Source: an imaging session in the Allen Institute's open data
# Inhibitory cells in visual cortex mark a new picture with a burst that remembers the last few minutes

When one photograph replaced another in front of this mouse, almost every inhibitory neuron measured in a patch of its primary visual cortex responded. The burst began 50 to 70 ms after the picture appeared and reached from layer 1 to the deepest cells imaged. Its size depended on how long ago that picture had last been seen, over a span of minutes. Pictures that raised a large burst were noticed more often, and slightly larger responses to repeats preceded the mouse's mistaken licks.

Yet the burst was a small part of what these cells did. Between changes they carried a pattern that identified the picture, and their overall level followed the shuffling of a mouse that ran for only 21 seconds in the hour.

## The cells and the task

Cortical inhibitory neurons fall into a few families. Parvalbumin cells restrain the cell bodies of excitatory neurons, somatostatin cells restrain their dendrites, and VIP cells mainly inhibit other inhibitory cells. Neurogliaform cells, common in layer 1, spread slow inhibition around themselves. In this four-month-old male mouse, the calcium indicator jGCaMP8s was targeted to all inhibitory neurons. The recording therefore shows them side by side, but cannot say which family a cell belongs to.

Eight planes, 36 to 318 µm deep and each about 400 µm across, were imaged nearly 11 times a second. Judging by depth, they span layer 1, layers 2/3 and probably the top of layer 4. The tissue drifted during the hour, and the account rests on 312 cell bodies that were bright enough and away from the edges. Activity is given as the percentage change in fluorescence (ΔF/F). A "response" is the rise within the first 250 ms of a flash, before nearly all of the licks it provoked. "Burst" means a surge in this signal, as single spikes were not resolved.

The mouse sat head-fixed on a running wheel. It was still in training, at the stage that introduces natural photographs. One of eight pictures flashed for 250 ms every 750 ms, with grey in between. After a median of 14 s the picture changed, and a prompt lick earned water. The mouse caught 132 of 180 changes (73%), typically nudging the wheel at 260 ms and licking at 380 ms. It was also impulsive. Premature licks cut short 579 of 789 trials, and it licked at 21% of repeated flashes that followed a pause in licking.

## 1. Nearly all inhibitory cells prefer a change

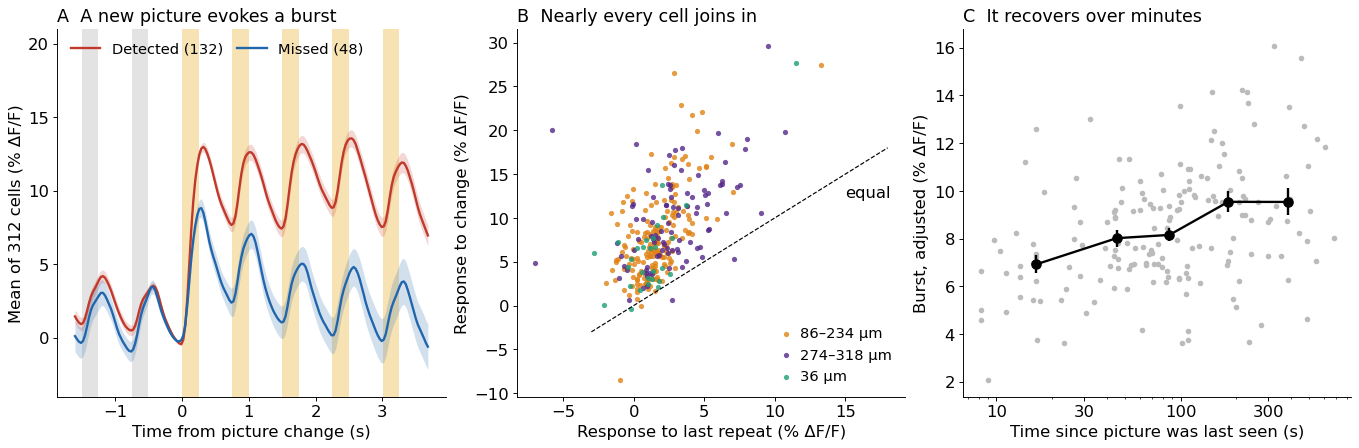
The average cell rose by 2.0% at the last repeat of the old picture and by 8.3% at the first flash of the new one (panel A; grey bars mark the old picture, yellow the new). Calcium left over from earlier flashes inflates this fourfold ratio, and allowing for it gives a ratio between two and three. By the second flash the response was down to 3.4%, so a single viewing produced most of the adaptation.

For so mixed a population, the agreement was remarkable (panel B). Of 312 cells, 307 responded more to the change than to the preceding repeat, 265 of them significantly. None significantly preferred the repeat. The deepest cells kept more of their response to repeats, with a ratio of 3.4 at 274–318 µm against 4.8 at 86–234 µm.

The burst did not need a lick or a reward. On 19 missed changes with the wheel still, the cells rose by 5.1%, against 1.0% one flash earlier. The surrounding mesh of inhibitory fibres also lit up. Even with that signal subtracted in full, about 90% of the cell bodies preferred the change, and about 60% did so significantly.

The probable source is adaptation of the excitatory input. A repeated picture wears down the synapses it uses, and a new picture arrives through fresher ones. A model built on such synaptic depression reproduces neural adaptation and some of the behaviour of mice in this task (Hu et al., 2021). Inhibitory cells that pool many inputs would all inherit the effect, whatever their family.

One known behaviour was scarce. In well-trained mice, familiar pictures suppress VIP cells, which ramp up during the grey gaps, whereas novel pictures drive them (Garrett et al., 2020). Here 236 cells rose with repeated flashes, 15 fell, and only 9 climbed late in the gap. This circuit may not yet treat the pictures as familiar. That is a guess, since the VIP cells are unidentified and decaying calcium hides weak ramps. By estimates of their firing, between 11 and 36 cells favoured the gap.

## 2. The burst takes minutes to recover

A picture that returned within 30 s of its last appearance evoked a burst of 6.9%. After more than two minutes away it evoked 9.5%, over a third more (panel C). Each doubling of the absence added 0.63 ± 0.14 percentage points across 178 changes (p < 0.001). These values allow for the identity of both pictures, movement, prior activity and time in the session. The trace of a picture thus survived while other pictures came and went. Longer absences also held more of those pictures, so either time or intervening pictures could be what erases it.

The effect belonged to the returning picture, because the flash just before it showed no such dependence. It was no longer clear by the second flash. The number of times the outgoing picture had repeated, always about ten or more, made no independent difference. The dependence was present in both halves of the hour.

The synapses in the model of Hu and colleagues recover with a time constant of 1.5 s, far too fast to explain this. A second, slower process is probably at work. Other experiments have found separable forms of response depression over seconds and minutes in mouse visual cortex, which depend on NMDA receptors (Chaloner and Cooke, 2022). A slow, picture-specific weakening of excitatory drive is the likeliest explanation here, though it could arise before the cortex.

Little wear accumulated over the hour. The burst stayed between 8.5% and 9.7% through five ten-minute stretches. It fell to 6.8% in the last, when detection also dropped to 55%. Waning motivation, more frequent changes and drifting focus could each explain that fall.

## 3. Pictures that raise a larger burst are noticed more often

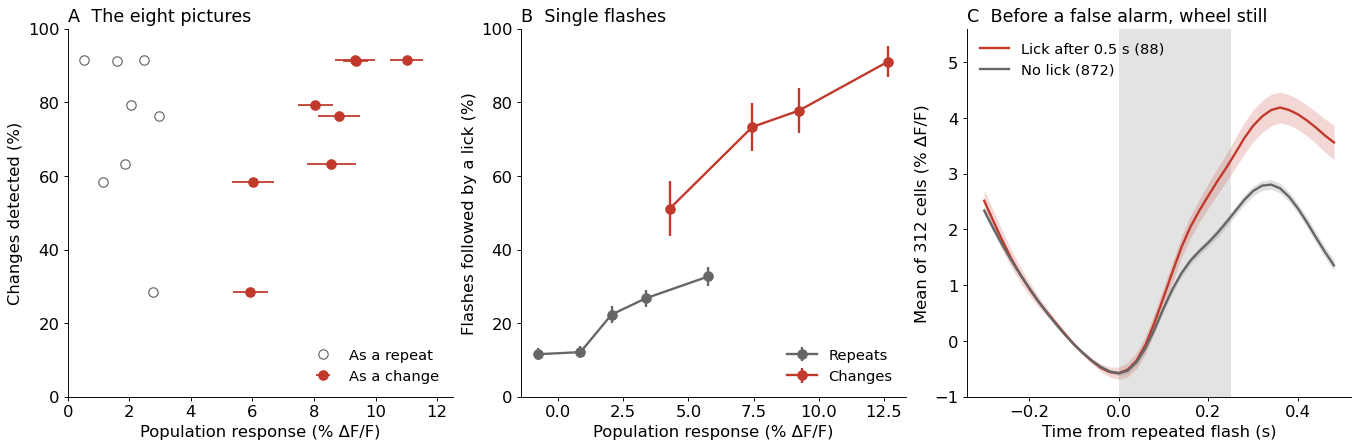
The eight pictures were far from equally detectable. The mouse caught 29% of changes to the hardest and 92% of changes to the easiest. The burst ranged from about 6% to 11% and followed the same order closely (panel A; r = 0.86, p = 0.007). The relation held when bursts were measured on detected changes alone (r = 0.80), so it does not merely reflect a different share of licks. With only eight pictures it is imprecise, and it weakened to 0.66 (p = 0.07) without the last ten minutes.

Responses to the same pictures as repeats did not predict detection (r = −0.34). The hardest picture gave one of the largest repeat responses, and one of the easiest gave the smallest. What went with detection was the drive a picture delivered when fresh.

From the smallest quarter of single bursts to the largest, detection rose from 51% to 91% (panel B), and reaction time shortened from 446 to 346 ms. The inhibitory population probably acts as a gauge of the excitation passing through this cortex, some of which goes on to trigger the lick.

The burst is probably not the decision itself. It was nearly 3 points larger on hits than on misses, but picture, time and movement accounted for half or more of that gap. The remainder, about one point, was of borderline significance and arose mostly late in the response, as the body was starting to move. The larger bursts after long absences brought no measurable gain in detection, though a modest gain could have been missed. And when the mouse was already moving, it caught 47% of changes instead of 79%, although the average burst was almost the same size (8.1% against 8.5%). Movement seems to have hindered acting on a change more than registering it.

## 4. False alarms follow a slightly larger response

The cells responded more strongly to some repeats than to others, and the mouse was likelier to lick after the strong ones. Across 1,774 repeats, licks followed 12% of the weakest fifth of responses and 33% of the strongest fifth (panel B).

The difference began before any measured movement. With the wheel still through the flash and the lick more than half a second away, the response was 2.4% on 88 false alarms, against 1.6% on 872 flashes without a lick (panel C). It was present within 200 ms of the flash. Most of it remained after allowing for picture, time, prior activity and recent licking (0.63 ± 0.19 points).

This extra activity was not simply a small burst. It kept growing after the flash as the wheel began to move, typically at 350 ms. Its distribution across cells resembled that of movement activity about as much as that of the burst.

Some false alarms may be perceptual errors, in which a repeat happens to get through the adapted pathway and resembles a weak change. An early motor command or an unmeasured facial movement would fit equally well. The mouse also used more than this one signal, since weak changes drew more licks than strong repeats of similar size.

The cells were also somewhat quieter before flashes that drew a lick, which might suggest that low inhibition opens a gate for action. That link vanished once movement and recent behaviour were considered. The mouse simply licked more readily when it was sitting still.

## 5. Beneath the burst, the cells identify the picture

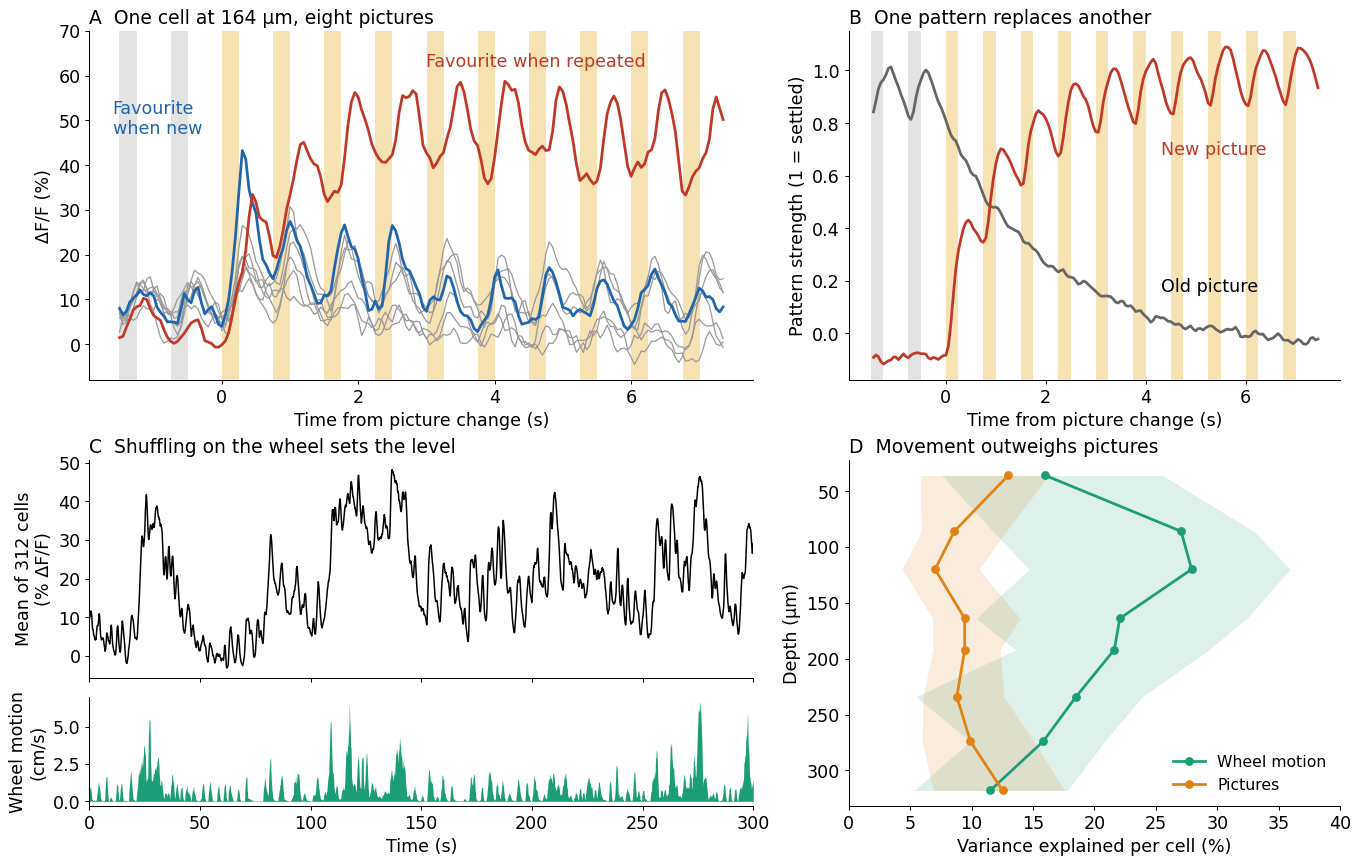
Although the cells agreed about change, they disagreed about pictures. In 294 of 312 cells, including 26 of the 29 in the layer 1 plane at 36 µm, the calcium level between flashes depended on which picture was repeating. The typical cell differed by 10 to 12% ΔF/F between its best and worst pictures in held-out stretches, and kept its preferences from the first half hour to the second (median r = 0.79).

The last 200 ms of a single grey gap was enough to identify the picture 97% of the time in held-out stretches, where chance is 12.5%. The layer 1 cells alone reached 72%. Preferences at the first flash were related to those at later flashes without being identical (r = 0.69, allowing for noise). The cell in panel A responded fastest to one picture when it was new, then settled on another.

The population pattern outlasted the burst (panel B). In the calcium signal it built up over about five flashes and still had 92% of its strength after 15 to 30 s of repetition, sinking to 74% in longer runs. When the picture was replaced, its pattern decayed with a time constant of about 2 s.

This lingering need not mean that the cells keep firing to hold the picture in memory. The rise and the fall mirror each other, as expected if each flash adds calcium that clears slowly. In estimated firing, the pattern was strongest at the first flash and settled at about two thirds of that strength. Estimated firing identified the picture 89% of the time during the flash but only 54% late in the gap, and even that could be leftover calcium.

The selectivity itself probably comes from wiring. Parvalbumin cells, although broadly tuned, are most strongly connected with excitatory neurons that share their preferences (Znamenskiy et al., 2024). Each picture would then recruit its own blend of inhibition, even after many repeats.

## 6. Small movements outweigh the pictures

Apart from its one short run, the mouse only rocked and nudged the wheel. These movements nevertheless dominated the population's overall level (panel C). Activity rose with wheel motion in 296 cells and fell in 6. In held-out stretches, with slow drift set aside, wheel motion predicted 63% of the variance of the population average, or 61% without the run. The pictures and their changes predicted about 13%. Licks and rewards together added less than two points, so the long plateau after a detected change gives little evidence of a separate reward signal. Nearly every bout of licking came with a nudge of the wheel, however, so the three are hard to tell apart.

In single cells the contest was closer. Movement outweighed pictures in about two thirds of them, and the balance varied with depth (panel D, medians and middle half of cells). At 120 µm, movement explained 28% of the typical cell's variance and pictures 7%. At 318 µm they were level, at 12% and 13%, and they were roughly level in layer 1 too. Deep cells were noisier, and the few with the cleanest signals did not show this shift, so the gradient is tentative.

Brain motion is an unlikely cause. A shift in focus should have opposite effects on cells drifting into the plane and cells drifting out. Instead, at least 96% of each group brightened with movement.

Running is known to recruit VIP, somatostatin and parvalbumin cells together during visual stimulation (Pakan et al., 2016), and fidgets engage up to about half of excitatory neurons (Ramadan et al., 2022). Here such small movements reached almost the whole inhibitory population. Arousal-linked acetylcholine and input from motor areas are probable carriers, and the peak near the top of layer 2/3 would fit the abundance of VIP cells there. Without a measure of the pupil, movement and arousal cannot be separated.

## 7. One layer 1 cell switches states, and another wakes when the flashes stop

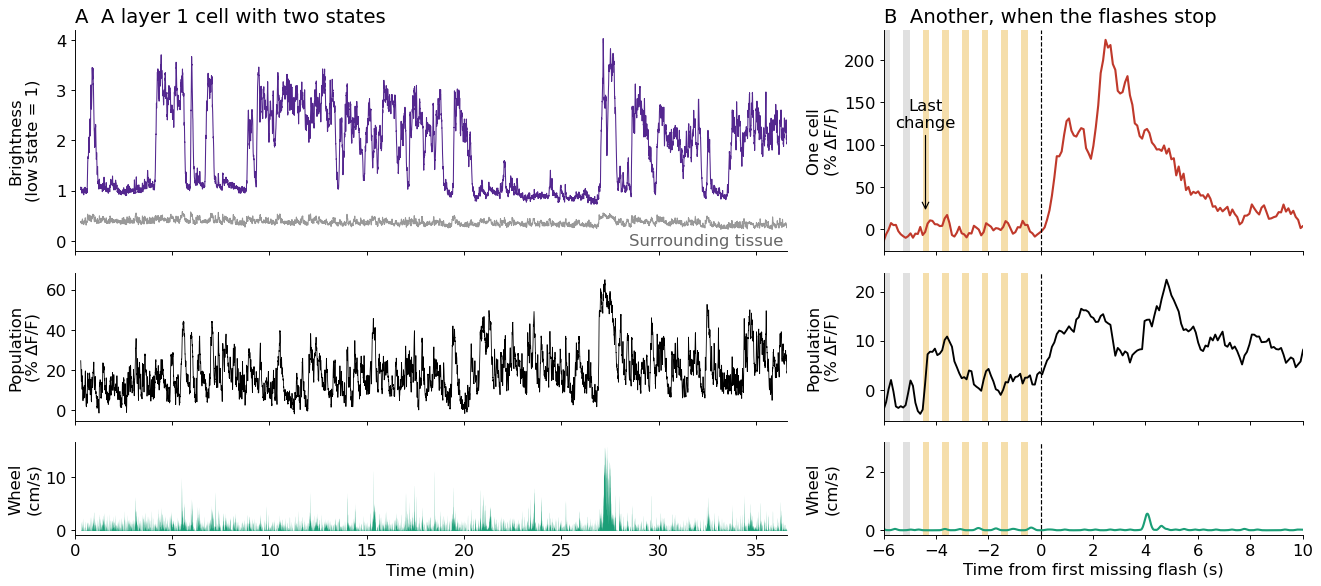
One cell at 36 µm switched between two states (panel A). It lay at the edge of the field, so it is not among the 312, and was followed for 36 minutes before drifting out of view. It entered its high state 16 times and stayed there for 9 to 247 s, typically about a minute. Once it stayed low for over six minutes.

The cell was about 2.3 times as bright in the high state, while the tissue around it brightened by about 5%. It was almost independent of the population (r = 0.07) and only loosely tied to movement (r = 0.20). It showed some dependence on the picture, yet its longest high state ran through eight changes.

Neurogliaform cells can enter a self-sustaining "barrage" of firing after prolonged excitation, a kind of firing that can last minutes (Suzuki et al., 2014). This cell may be a natural example, which would place the dendrites around it under minute-long spells of inhibition. Both its identity and the mechanism are guesses.

A second layer 1 cell had been nearly silent for 40 minutes when the task ended (panel B). Within about 0.3 s of the moment the next flash was due, it began climbing to roughly 220% ΔF/F, its largest event of the hour. The wheel was still, and the mouse had not licked for 90 s.

This cell had company. Sixty-five cells rose more than they did at 99% of other still moments, including 33 of the 85 at 86–120 µm. The population's rise exceeded that in any equally long still period of the task, though movement often raised it further. It resembles the response of VIP cells to an omitted flash (Garrett et al., 2020), though this training stage contained no omissions. It happened only once, and release from suppression, arousal or a change in the display could explain it as well as a broken expectation.

## What the circuit seems to do

In this one mouse, the inhibitory population carried three signals at once. A shared level followed the body, a pattern across cells followed the picture, and a brief common burst reported how fresh the picture was, over seconds and over minutes. A reasonable guess is that the burst scales inhibition to the surge of excitation a new picture brings, and so mirrors the evidence the mouse acts on. Whether it helps detection, limits it or merely accompanies it cannot be told without perturbing the cells.

